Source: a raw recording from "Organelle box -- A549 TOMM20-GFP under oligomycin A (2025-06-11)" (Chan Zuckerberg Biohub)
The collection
Live, uninfected A549 human lung adenocarcinoma cells, GFP-tagged at the endogenous TOMM20, were given oligomycin A (0.5 or 5 µM), which blocks mitochondrial ATP synthase, or the vehicle DMSO, and imaged in 3D on an Andor Dragonfly spinning-disk confocal. Treatment came 3 h or 21 h before the first frame; each condition has nine fields in one well.
This movie: one field of well 05, given 0.5 µM oligomycin A 3 h before the first frame. Top left: TOMM20-GFP (mitochondrial outer membrane), the archive's maximum projection, which may not span the cells' whole depth. Top right: brightfield, one plane. Bottom left: nuclear stain. Bottom right: merge, GFP green and nuclei magenta. Only 3 frames, at 3, 4 and 5 h after treatment, so cells can move, divide or detach unseen between them. 0.349 µm per pixel. Fluorescence is reduced in size and shown at gamma 0.7 with fixed contrast; the brightest parts can saturate. Bleaching, drift and focus are not corrected. Fields of one well may overlap and are not independent replicates. The field was not chosen for what it shows and may be uneventful.

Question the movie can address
Do the mitochondrial marker, nuclei and cell shape change between 3 and 5 h of this treatment, and if so how?

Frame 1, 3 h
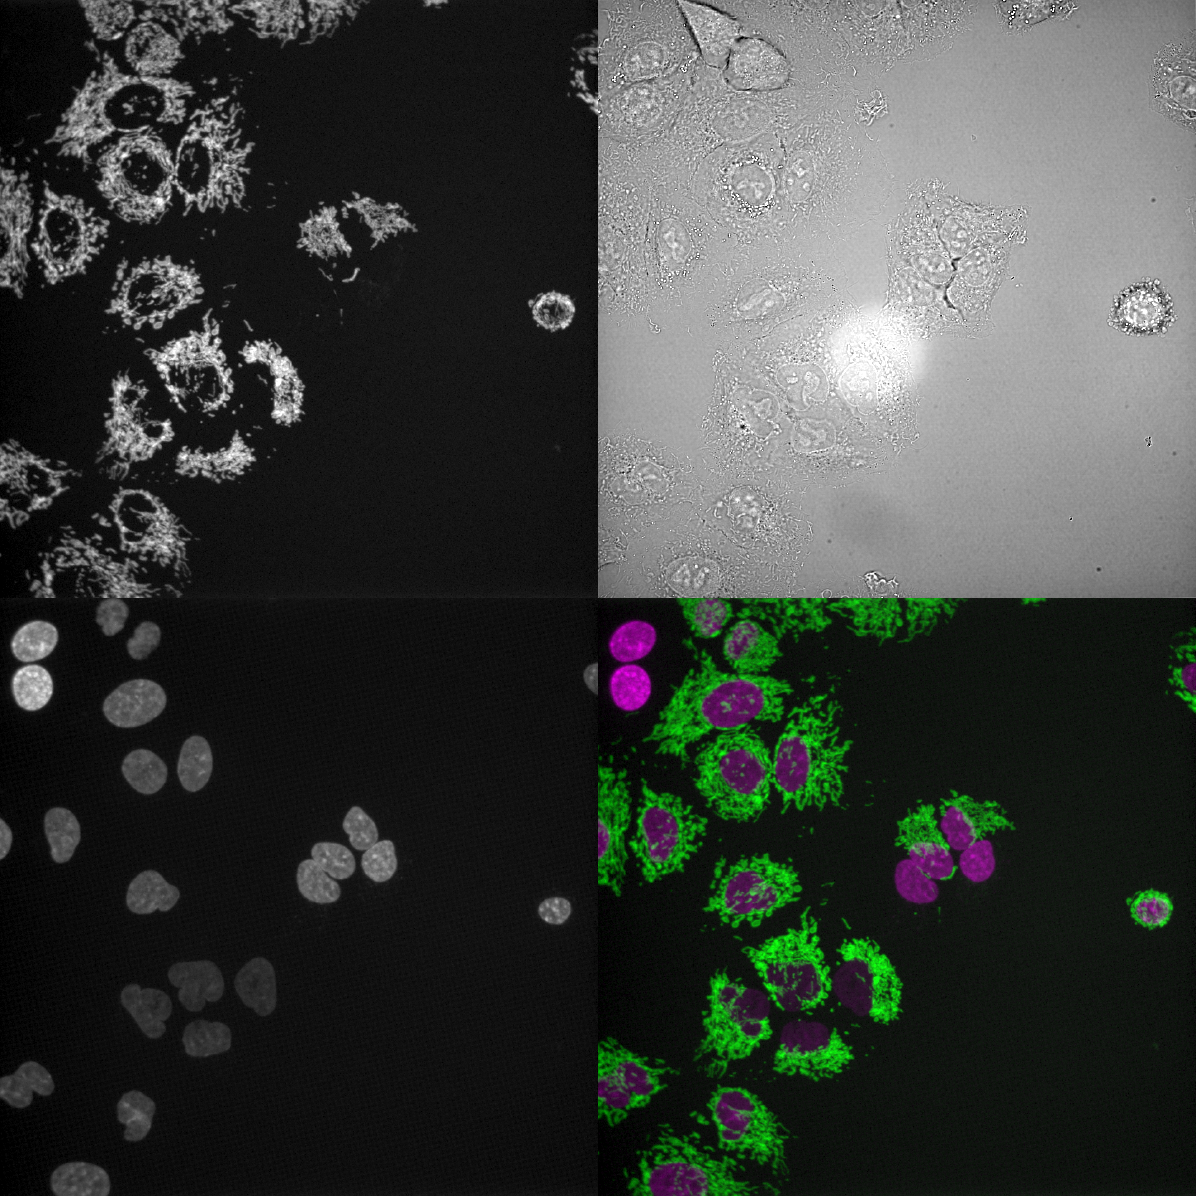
These A549 cells make ATP by glycolysis and in mitochondria, where respiration pumps protons out and ATP synthase uses their return flow. Oligomycin blocks that return path, which in other work raises membrane potential, slows respiration and pushes cells toward glycolysis; energy stress can also tip the fusion–fission balance toward fragments. TOMM20, an import receptor, outlines the mitochondria but reports neither ATP nor potential.

Three hours into treatment, most cells remain spread and attached, with intact interphase nuclei, several of them lobed or indented. Their mitochondria crowd around the nucleus as dense tubules and short rods, thinning into separate pieces at the margins. A vehicle field of the same age has similar tubules, with some longer ones, so any drug effect on the network is still modest. One mid-field cell carries rounder, swollen-looking mitochondria at its edge, perhaps an early stress response, but without a pre-treatment frame that could be its ordinary state. Several cells hold their mitochondria on one side of the nucleus.

The population is mixed. The two brightest nuclei, and two in the isolated four-cell group, have little or no TOMM20 around them although brightfield shows cells there; they probably lack or weakly express the tag, rather than lacking mitochondria. One isolated cell is rounded, its rim studded with small blebs, and its nucleus is small and spotted, so it is either poorly attached or dying.

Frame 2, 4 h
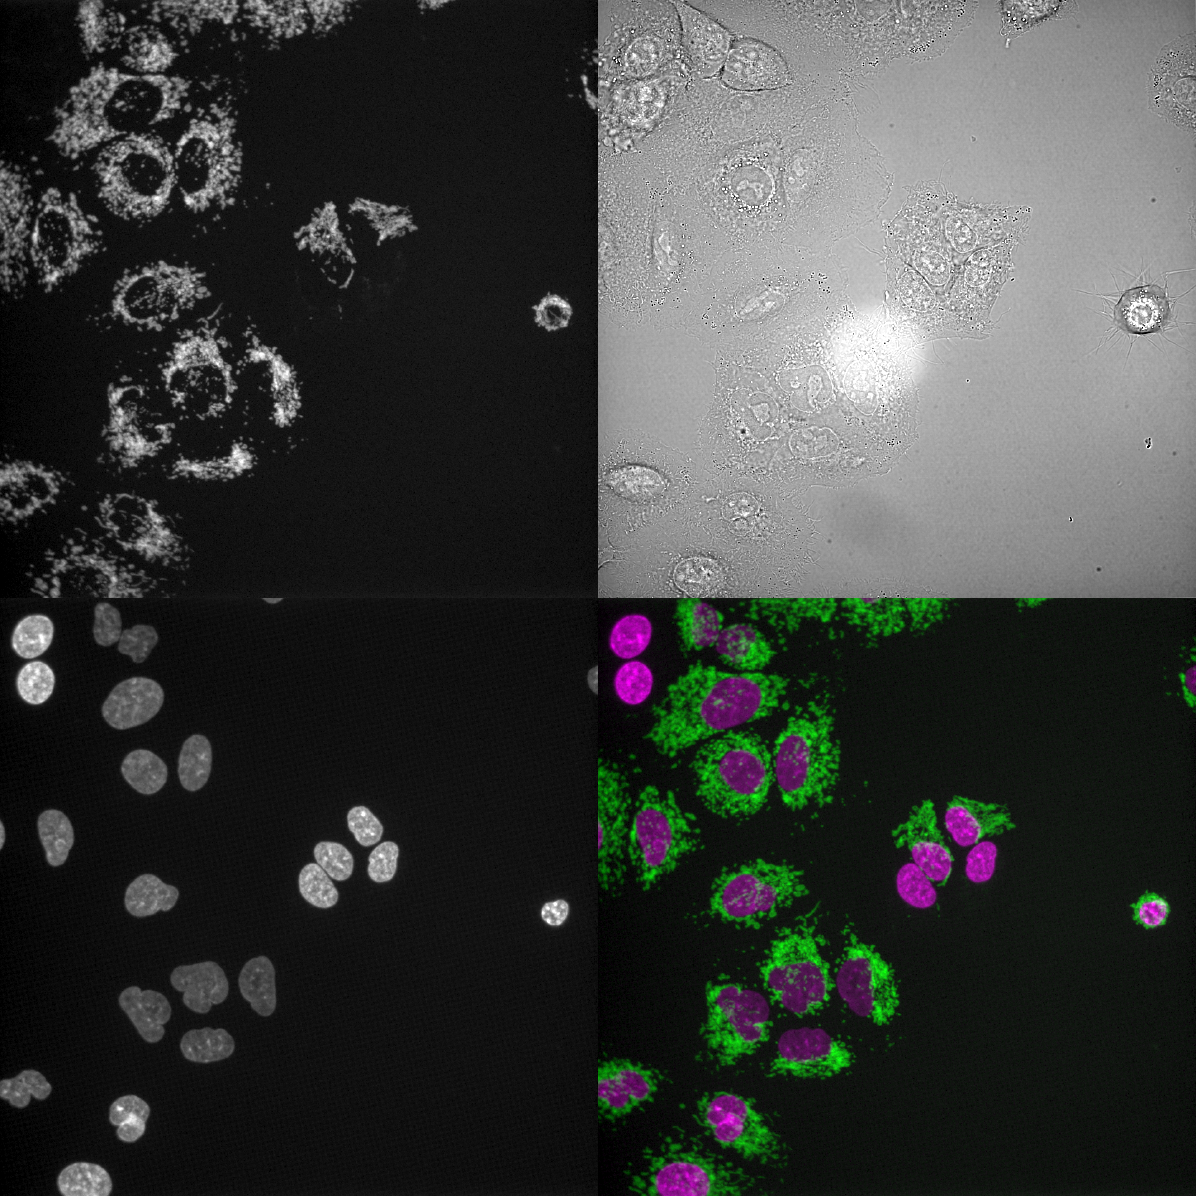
Across most of the field the mitochondria have shortened: the tubules and rods of 3 h are now mostly short pieces and dots, still clustered around the nucleus but sparser at the margins. Fission has probably outpaced fusion; in other cells, energy stress does this through AMPK acting on MFF, a receptor for the fission protein DRP1 (PMC11451547). Depolarised mitochondria can instead contract into globules without dividing (PMC5762872), and TOMM20 cannot tell these apart. A vehicle field changes much less over this hour, so light alone is a weaker explanation, though drug and light may act together. Defocus alone is unlikely, because the two tagged cells of the four-cell group keep clear tubules.

Most nuclei take up more signal while the cells are still spread. Nuclear brightness rises about 1.6- to 2-fold in the four-cell group and more than doubles in the lower cluster of four, whose nuclear area hardly changes; one folded lower nucleus nearly triples, and only the brightest and largest nuclei change little. Dye uptake therefore explains this better than chromatin compaction, which may add in the four-cell group, whose nuclei are 5–12% smaller. The dark clefts inside that group are paler but not clearly closed.

One of the two cells with the brightest nuclei thickens and blebs at its margin. The isolated round cell has lost its blebs and bears thin radiating processes reaching beyond its 3 h outline, so it may have spread or probed outward in between; its small nucleus has brightened.

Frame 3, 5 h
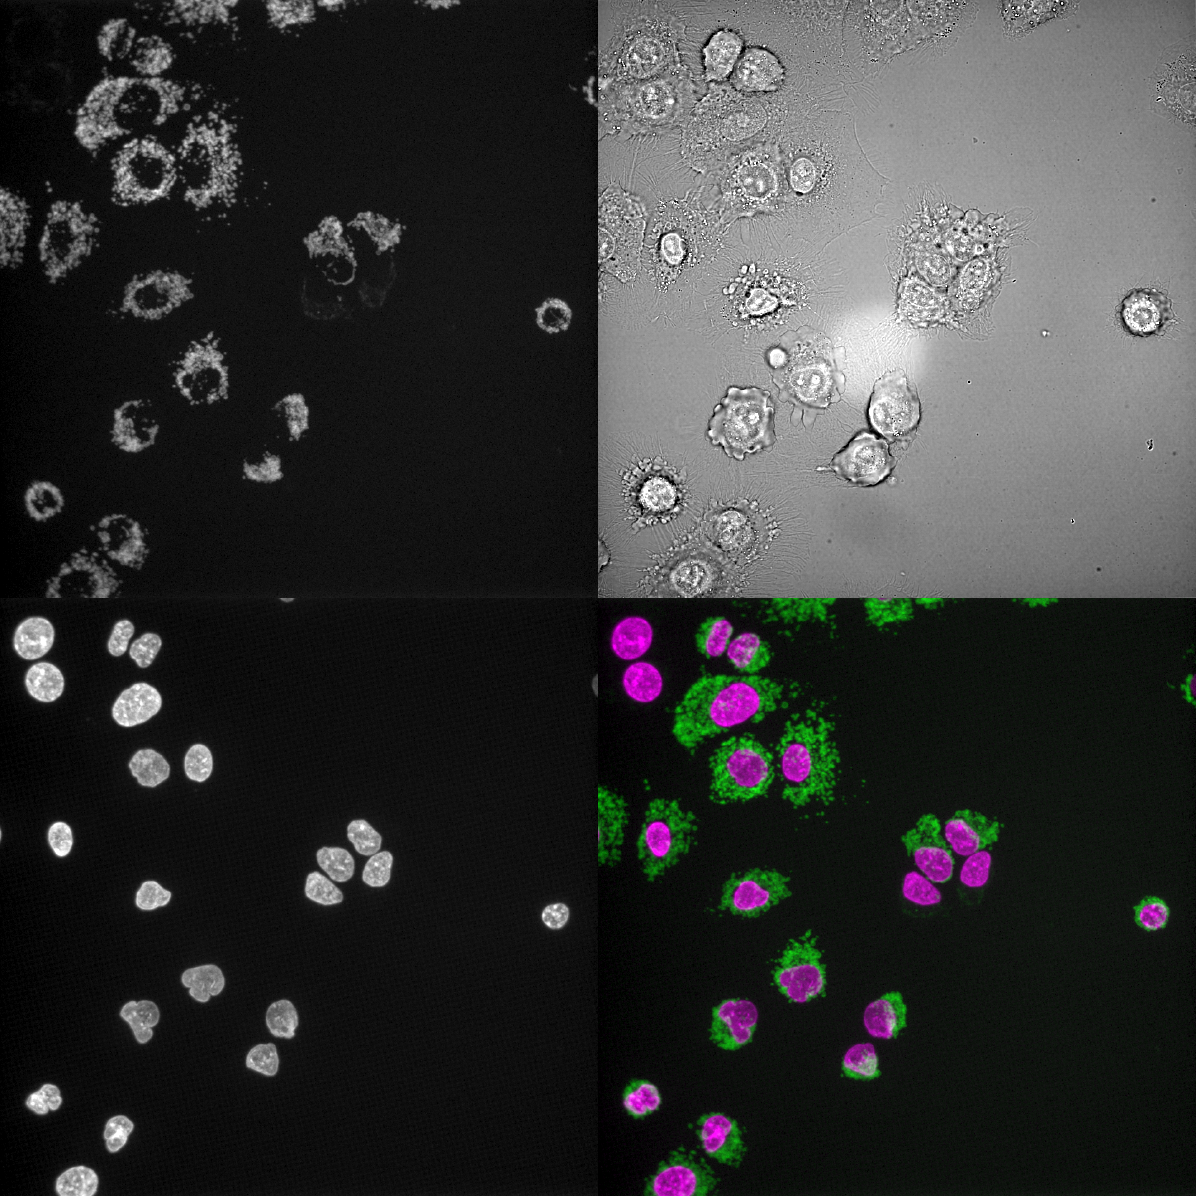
Between 4 and 5 h many cells pull in their spread margins, a faster and broader change than in the previous hour. Several round up with ruffled or blebbed edges, and others leave thin radiating strands that are probably retraction fibres; a few along the upper side of the field stay largely spread. Adhesion is probably losing to cortical actomyosin contraction. Blebbing usually needs ATP, so glycolysis may still supply some. A vehicle field stays mostly spread over this hour while a second field of this well retracts too, so oligomycin probably contributes, alone or by sensitising cells to light.

Most nuclei shrink, many by 25–50% in area, and brighten further. A retracting cell lets its nucleus become taller and narrower, which could explain the smaller area, but brightening began before the shrinkage, so dye uptake probably adds; compaction remains possible. No nucleus has broken into apoptotic bodies. The two brightest nuclei shrink least, although their cells have also drawn in and left fibres.

The mitochondria crowd closer to the nuclei, and the TOMM20-marked area falls by over a third, partly because rounded cells stack mitochondria in depth. In the mid-field cell and the four-cell group some TOMM20 forms hollow rings, about 2 µm across in the mid-field cell, which suggests swollen, rounded mitochondria. The four-cell group now retracts, with vacuole-like bodies, smooth blebs and shorter mitochondria; faint TOMM20 in its lower cells and around the two brightest nuclei supports weak expression. The isolated cell keeps only short fine fibres and some rim blebs, leaving its fate open.

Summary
A549 cells can make ATP by glycolysis as well as through ATP synthase, which oligomycin blocks; stressed mitochondria often divide faster than they fuse. At 3 h most cells were spread, with TOMM20 outlining tubules and short rods around interphase nuclei, much as in a vehicle field. By 4 h most of these mitochondria had become short pieces and dots and most nuclei had brightened, several more than twofold, while most cells were still spread and nuclear areas had changed little. The four-cell group brightened too, but its tagged cells kept tubules. By 5 h many cells had retracted, some rounding with ruffled or blebbed edges or leaving probable retraction fibres, and most nuclei were clearly smaller. Mitochondria were crowded inward, some as hollow rings that suggest swelling, with shorter pieces in the four-cell group too. No nucleus visibly broke into apoptotic bodies. A plausible sequence is mitochondrial shortening and dye uptake, then loss of adhesion, with nuclei narrowing as cells retract, but hourly frames cannot establish cause.

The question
All three change. The TOMM20-marked network shortens between 3 and 4 h in most tagged cells, and its area has roughly halved by 5 h. Most nuclei brighten from 4 h and shrink between 4 and 5 h. Cell retraction is mainly seen at 5 h. A second field of this well repeats this, and a 5 µM field ends with strong blebbing. A vehicle field over the same hours shows slower, milder mitochondrial shortening, slight nuclear brightening, no nuclear shrinkage and little retraction. Oligomycin therefore probably contributes, but each comparison is one field of one well. Cells given 0.5 µM for 21 h also began spread with tubules and shortened them over the next 2 h, so drug exposure alone does not set the timing; light or dye stress may combine with it. TOMM20 measures neither ATP nor membrane potential, and death is unproven.

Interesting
1. The tagged cells of the four-cell group keep tubules at 4 h although their nuclei brighten with the others. The two responses may therefore be separable, though this is one group. Minute-scale imaging in vehicle and drug, with DRP1 loss, could test whether shortening needs fission and whether retraction needs shortening.

2. Nuclear brightening probably includes dye uptake, because it precedes shrinkage, and a 21–23 h vehicle field brightens about 1.8-fold without shrinking. Falling dye export is one speculative route: if the stain is Hoechst, ATP-driven ABCG2 can expel it, but only about 6% of A549 cells formed a dye-expelling side population in one study (PMC6000669). Integrated 3D nuclear intensity, with and without the ABCG2 inhibitor Ko143 or with a histone tag, would separate uptake from compaction.

3. The drug may make cells sensitive to imaging: cells 21 h into treatment look healthy at their first frame, yet their mitochondria shorten once imaging begins. Recovery or adaptation in that separate well could also explain their healthy start. Treated fields imaged only once, at 5 h, beside fields imaged hourly would test this directly.

